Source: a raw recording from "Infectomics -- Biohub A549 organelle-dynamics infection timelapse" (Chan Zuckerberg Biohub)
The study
Live A549 human lung adenocarcinoma cells carrying fluorescent reporters are imaged in 3D over time on Mantis, a combined label-free and light-sheet microscope. With this marker, 45 fields were filmed with dengue virus (MOI 5) and 9 as uninfected controls. Fields of one well can overlap, so they are not independent replicates.

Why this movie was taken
It is one dengue-virus field of a collection made to follow organelles during infection; nobody chose it for what it shows. Left panel: fluorescence, green = TOMM20 (mitochondria), magenta = pAL40 (viral infection reporter). The record does not explain pAL40; from general knowledge, flavivirus sensors of this kind are anchored in the endoplasmic reticulum and move into the nucleus once the viral protease cuts them. Right panel: label-free phase, same field, one plane. 67 frames, 30 min apart, 4 to 37 h after infection; 0.227 µm per pixel. Fluorescence is a projection that may not span the cells' whole depth, shown with gamma 0.7 and fixed contrast; the brightest parts can saturate. Bleaching, drift and focus are not corrected.

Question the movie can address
Do the reporter's location and brightness, the mitochondria and the cells' shape and number change over this period, and if so when and in which cells?

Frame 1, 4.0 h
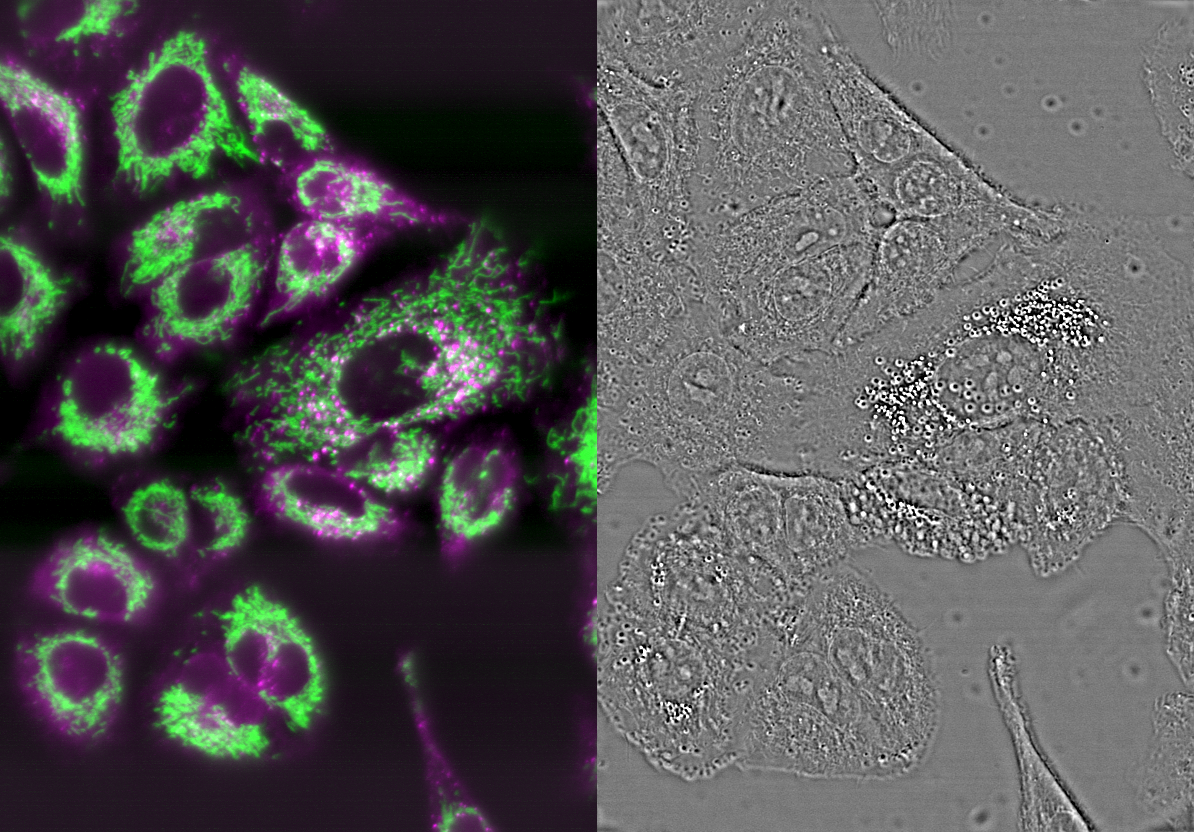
These are A549 lung epithelial cells, spread and attached in a loose sheet with open gaps. TOMM20, part of the import complex on the outer mitochondrial membrane, outlines mitochondria packed around the nuclei, mostly as dense threads. In the largest, flattest cell they fan out as separate short rods and filaments. Dengue virus is known to enter by endocytosis, translate its genome as one polyprotein at the endoplasmic reticulum and cut it with the NS2B-NS3 protease. If pAL40 is a typical protease sensor, cleavage would release it from the ER into the nucleus, so the movie can test whether that happens and whether mitochondria and cell survival change with it.

At 4 h no nucleus clearly stands out above its cytoplasm in pAL40, as expected if little protease has been made; this does not show which cells carry virus. The reporter lies mainly in the cytoplasm, with a weak haze over several nuclei that may be uncleaved background or out-of-focus light. Its level already varies between cells, and the large cell holds many bright puncta, probably vesicles or lysosomes, near refractile granules that could be lipid droplets. Phase shows intact nuclei with nucleoli and flat margins, so the cells look viable, though a few are already heavily granular.

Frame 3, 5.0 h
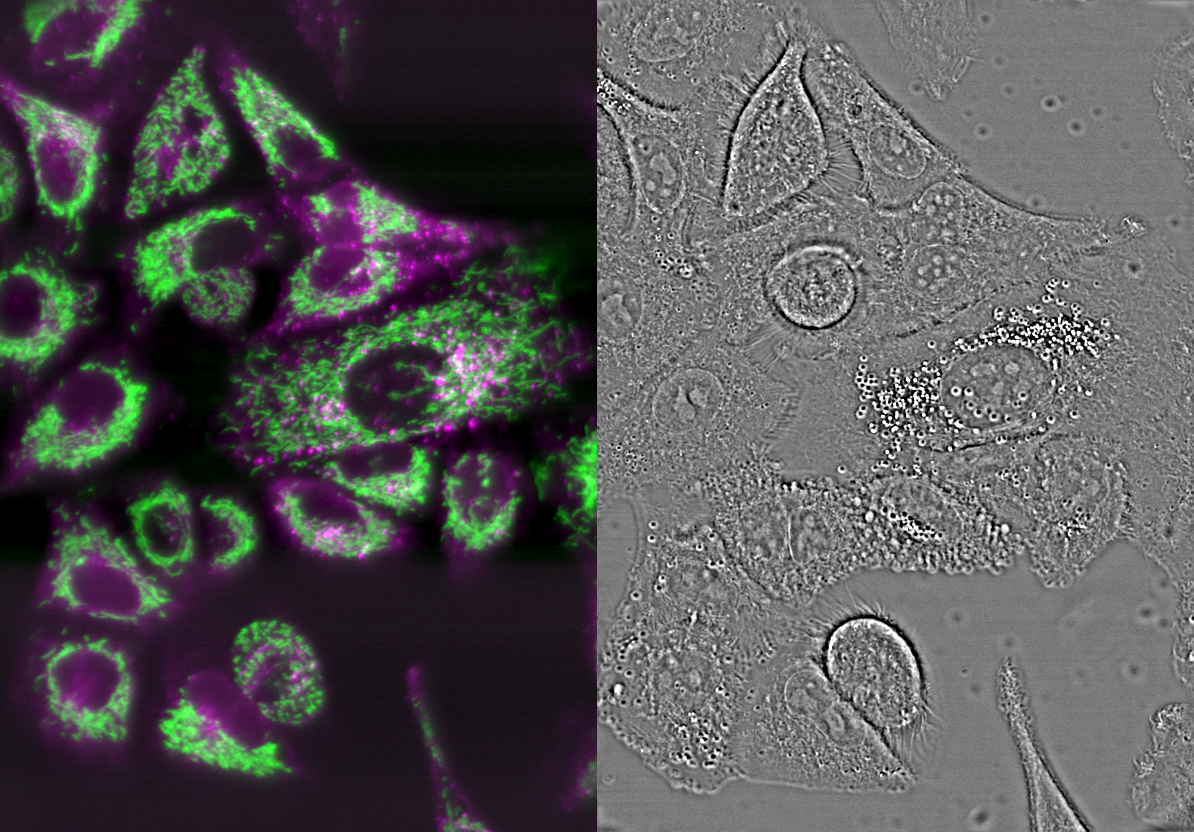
Three previously flat cells draw in and round up between 4.5 and 5.0 h, most likely entering mitosis. Two become compact and refractile while the one near the upper edge is still tapering, and all keep fine retraction fibres anchored where they had spread. Their mitochondria, until now a ring around a clear nucleus, spread as short pieces through the cell body, including the former nuclear area. In dividing cells generally, Cdk1 drives cortical rounding, Drp1-mediated mitochondrial fission and nuclear envelope breakdown. I cannot make out condensed chromosomes, so early detachment or death remains possible, but the absence of blebbing argues against apoptosis. Nothing ties this to dengue.

The small pair beside the large cell flattens against each other, possibly daughters of an earlier division. Their nuclei carry diffuse pAL40 at roughly cytoplasmic level, too ambiguous to call cleavage. In the rounding cells, nuclear localisation cannot report protease activity if the envelope has opened. Mitochondria elsewhere keep their perinuclear arrangement.

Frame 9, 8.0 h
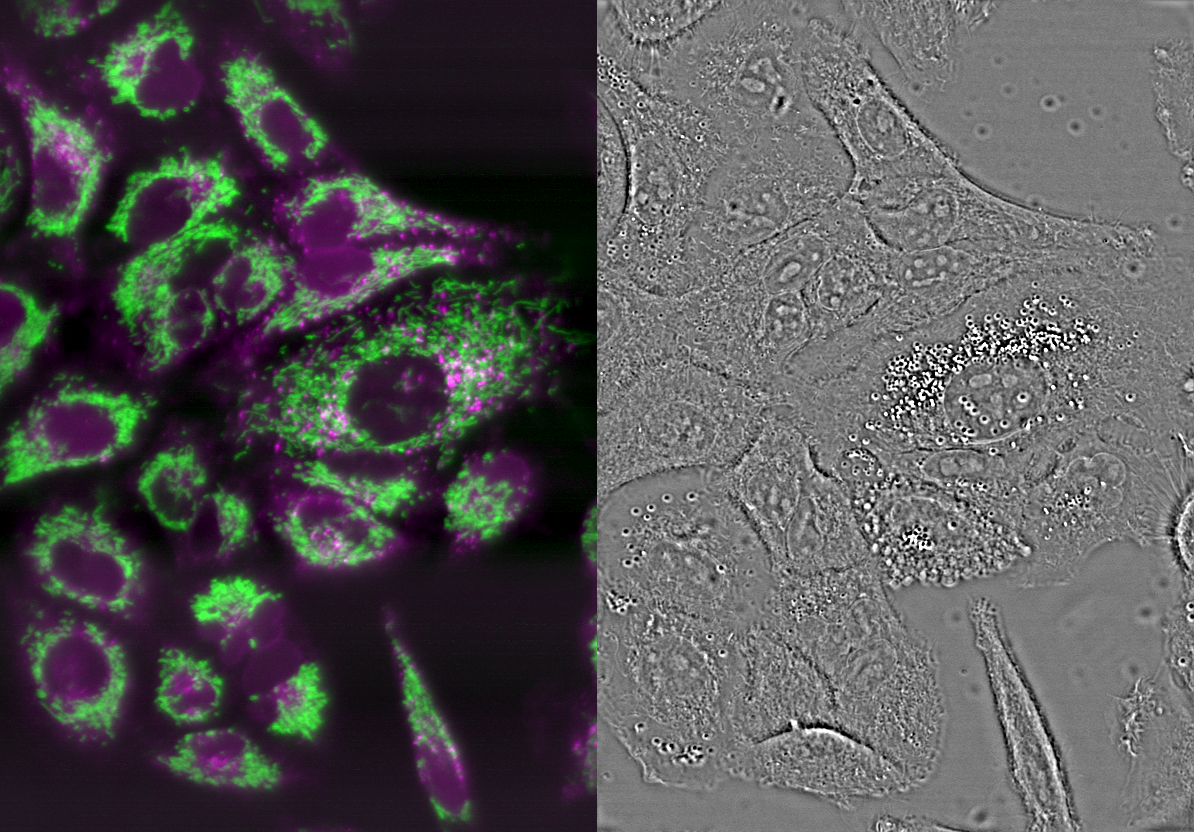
The three rounded cells were in mitosis: each has become two daughters by 5.5 h, which settles the earlier doubt about detachment or death. By 6.0 to 6.5 h the daughters have flattened back into the sheet, and their mitochondria, split between them as short pieces, gather again beside or around cleared nuclei. A neighbour of the lowest pair then rounds at 7.5 h and is two cells by 8.0 h, one still steep-edged. So at least four cells complete division in 3 h, and virus exposure has not halted the cycle here. This cannot show whether those cells are infected.

Several nuclei, including the lower daughters and the pair beside the large cell, carry diffuse pAL40, but there is no stepwise nuclear rise in non-dividing cells. In new daughters, reporter could simply be trapped as the envelope reforms, so this is weak evidence of cleavage. Mitochondria in non-dividing cells stay threadlike and perinuclear, and the large cell's refractile granules regroup along one side of its nucleus.

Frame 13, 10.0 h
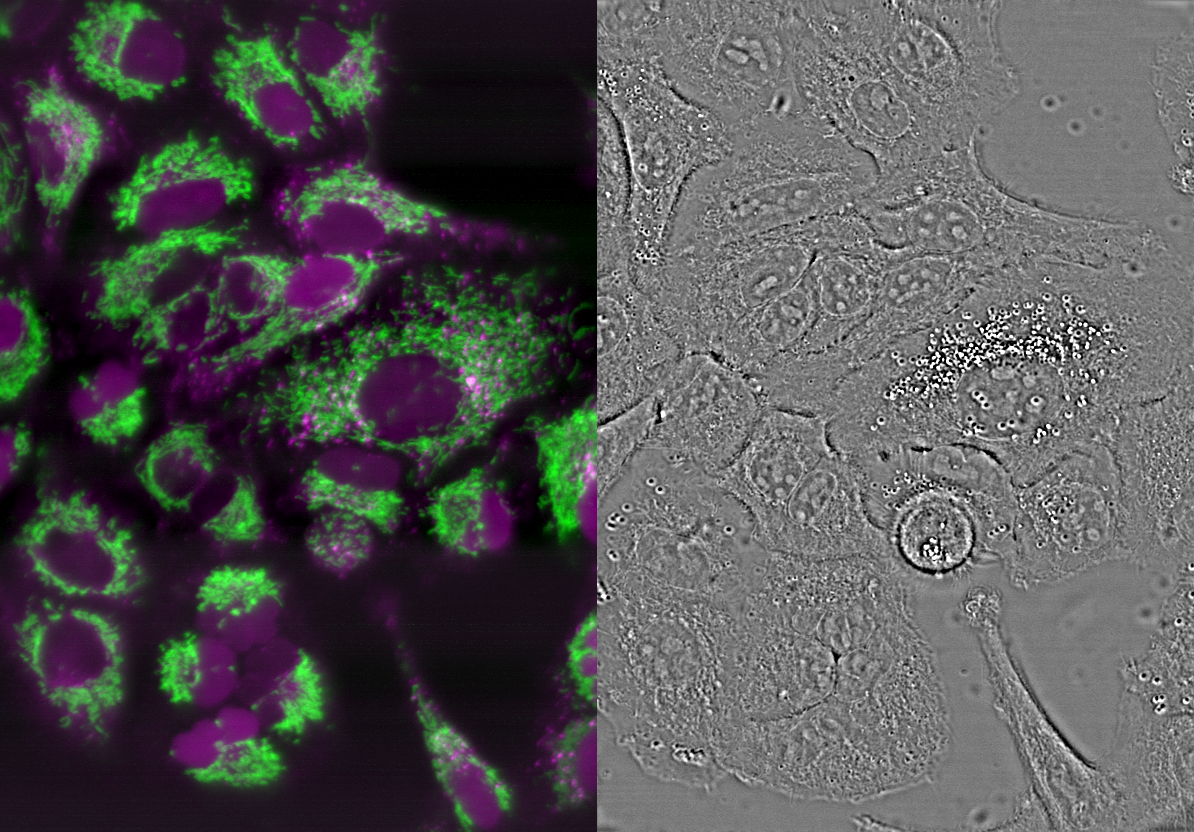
PAL40 is now gathering in nuclei, including those of cells that have not divided while I watched. The large cell's nucleus fills with diffuse signal as its cytoplasmic puncta become fewer, and its upper neighbour's nucleus stands out clearly by 10 h. Trapping after mitosis cannot explain these cells, so the case for protease cleavage is stronger than at 8 h. The rise is gradual and varies between cells. Slow leakage alone explains it poorly, because uninfected fields of this experiment keep most nuclei dimmer than their cytoplasm at the same age. A comparable ER-anchored dengue protease sensor began entering nuclei at about 8 h [PMC9640912], although pAL40's own design is undocumented.

Mitochondria stay threadlike. In the lower daughters they sit as caps beside the nuclei rather than around them, probably a result of respreading after division.

The cell cycle continues: one cell at the left of the sheet rounds at 8.5 h, is two by 9.0 h and has flattened by 10 h. The granular, rough-edged cell below the large one draws in from 9.5 h and is a small sphere with dimmer, scattered mitochondria by 10 h. This could be mitosis or early death.

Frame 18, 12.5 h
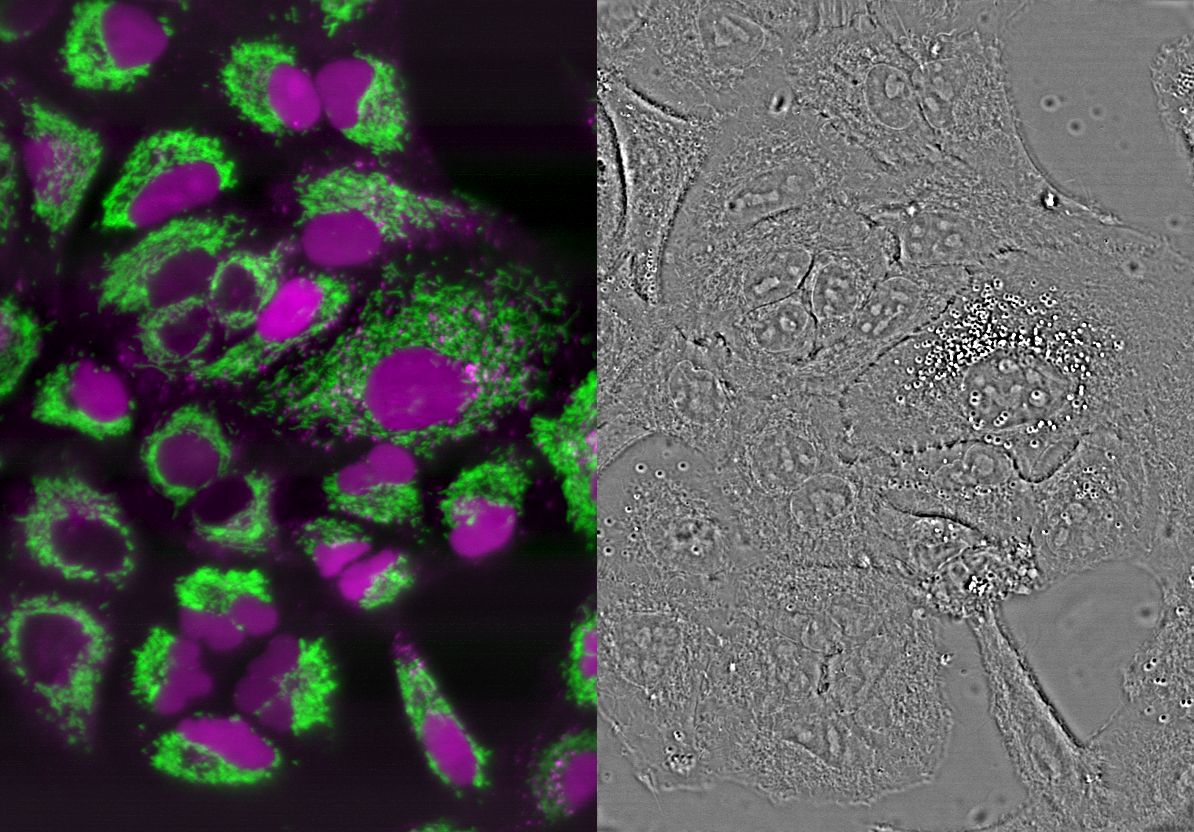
PAL40 is now concentrating in many nuclei, but unevenly. The large cell's upper neighbour is brightest, and the large cell's own nucleus and the upper pair brighten steadily. Meanwhile the cluster of small cells beside that bright neighbour and the ring-shaped cells at the lower left stay dim. Such contrast between adjacent cells makes a focus shift an unlikely cause and fits NS2B-NS3 cleavage starting at different times. Uninfected fields show no such accumulation, which argues against simple leakage.

The small granular sphere was in mitosis, not dying: it is two cells by 10.5 h, and both daughters respread from 11.5 h. Their nuclei regain pAL40 by 11 h and soon exceed their cytoplasm, suggesting import of soluble reporter rather than passive trapping alone. If so, cells with active protease can still divide.

Mitochondria remain threadlike, often capping one side of the nucleus. Several capped nuclei are lobed or indented, and the one just below the large cell becomes more so. Perinuclear viral membranes could cause this, but so could post-mitotic shape or crowding.

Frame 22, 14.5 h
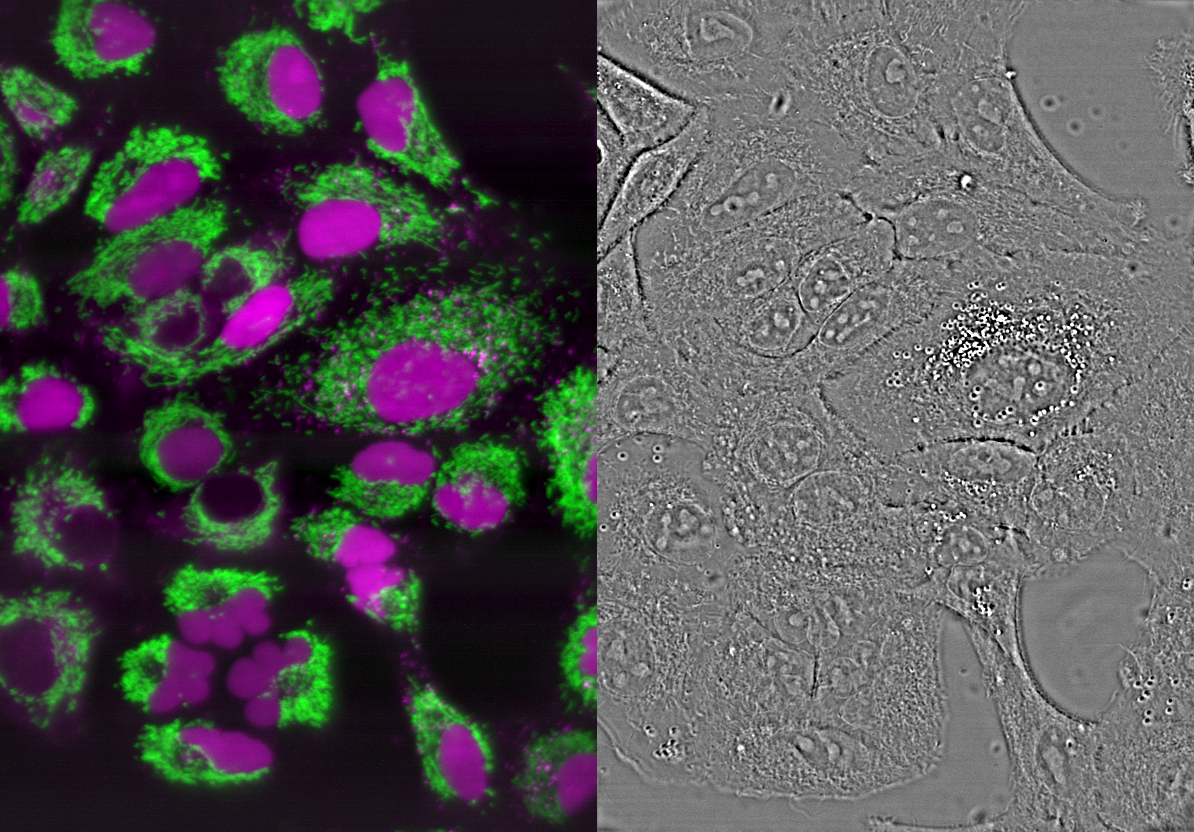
PAL40 accumulation in nuclei is spreading, still cell by cell. The oval nucleus just above the large cell brightens steadily until it approaches the brightest one, the elongated nucleus beside the small-cell cluster. The cluster's uppermost nucleus now rises modestly, while its two smaller neighbours and the lower-left ring-shaped cells stay dim. This fits cleavage starting at different times, although differences in reporter expression could contribute.

Two cells at the left edge round by 13.0 h. The upper one, fully in view, is two cells by 13.5 h and its daughters are respreading by 14.5 h. Its pAL40 scatters through the cell at rounding, probably as the envelope opens, then returns to small daughter nuclei, but by 14.5 h it is indistinct in one daughter, so nuclear retention is not assured.

The indented nucleus just below the large cell smooths to an oval by 14.5 h, so its shape was reversible, which weakens the viral-membrane explanation there; the lower group remains deeply lobed. Mitochondria stay mostly threadlike, though the large cell's look shorter, possibly early fragmentation or focus.

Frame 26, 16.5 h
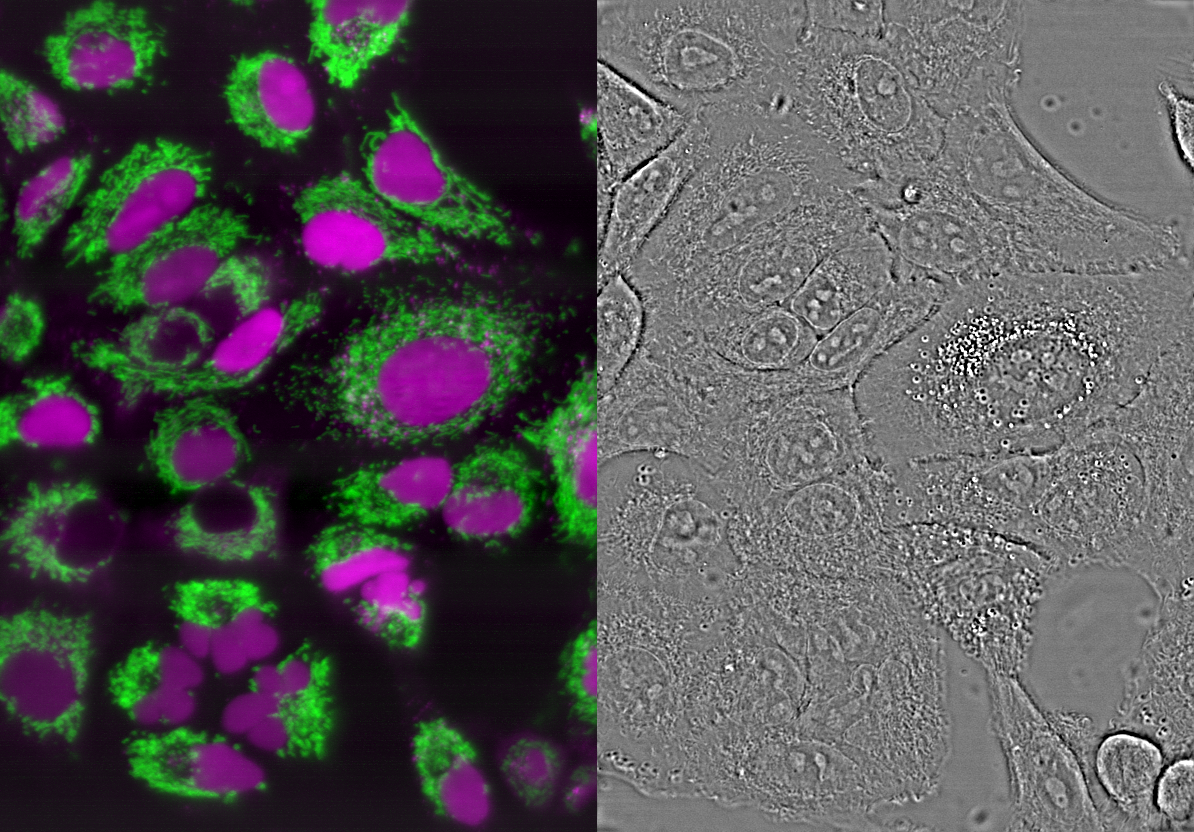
PAL40 keeps accumulating in nuclei at different rates. The oval nucleus above the large cell now rivals the elongated one beside the small-cell cluster. Among the lower-left ring-shaped cells, the lowest now rises modestly, while its two neighbours and the cluster's two small nuclei stay dim. This fits staggered cleavage, though expression differences remain possible.

At the left edge, the daughter whose nuclear pAL40 was indistinct at 14.5 h regains it as both respread, so that loss was temporary. Nuclear import resuming after envelope reassembly is likely, or the nucleus had been obscured by the rounded cell. Near the lower right edge, a cell with nuclear pAL40 rounds at 16.0 h and is two cells by 16.5 h: reporter-positive cells still divide.

The granular pair below the large cell changes most: their nuclei shift against each other, one becoming bar-shaped and the other irregular, amid coarse granules. Crowding or early virus-induced damage could explain this; neither blebs. Mitochondria show no sheet-wide fragmentation, and the large cell's remain a perinuclear network with short peripheral rods.

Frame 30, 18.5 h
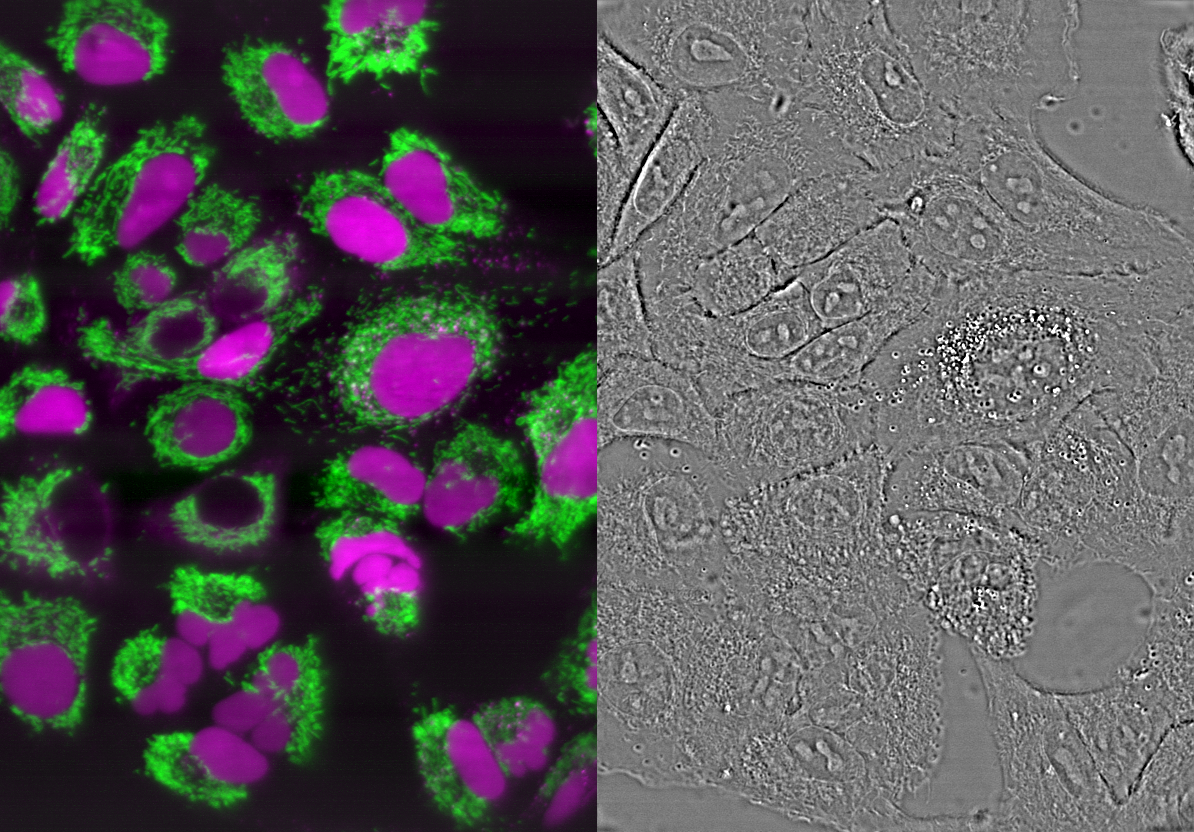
Reporter-positive cells are still cycling. The uppermost cell of the small-cell cluster, whose nucleus had only begun to accumulate pAL40, stays flat to 17.5 h, draws up with steep edges at 18.0 h and is two cells by 18.5 h. Its pAL40 disperses at rounding, as expected if the envelope opens, then reappears in both small daughter nuclei within 30 min, so import probably resumes quickly. The lower-right daughters respread by 17.0 h and their nuclei keep signal. The cluster's two dim nuclei and two lower-left ring-shaped cells still lag, so cell-to-cell differences persist.

The granular pair below the large cell looks increasingly strained: its margin pulls in, granules pack more densely, and its intensely pAL40-positive nuclei press together as a crescent over rounded lobes. These two cells are daughters of the division seen at 10.5 h, so overlapping nuclei explain the shape more simply than nuclear fragmentation. A right-edge cell, partly out of view, becomes rough and blebbed from about 17.0 h, possibly dying.

The large cell's mitochondria draw closer around the nucleus with pAL40 puncta among them; sheet-wide fragmentation remains absent.

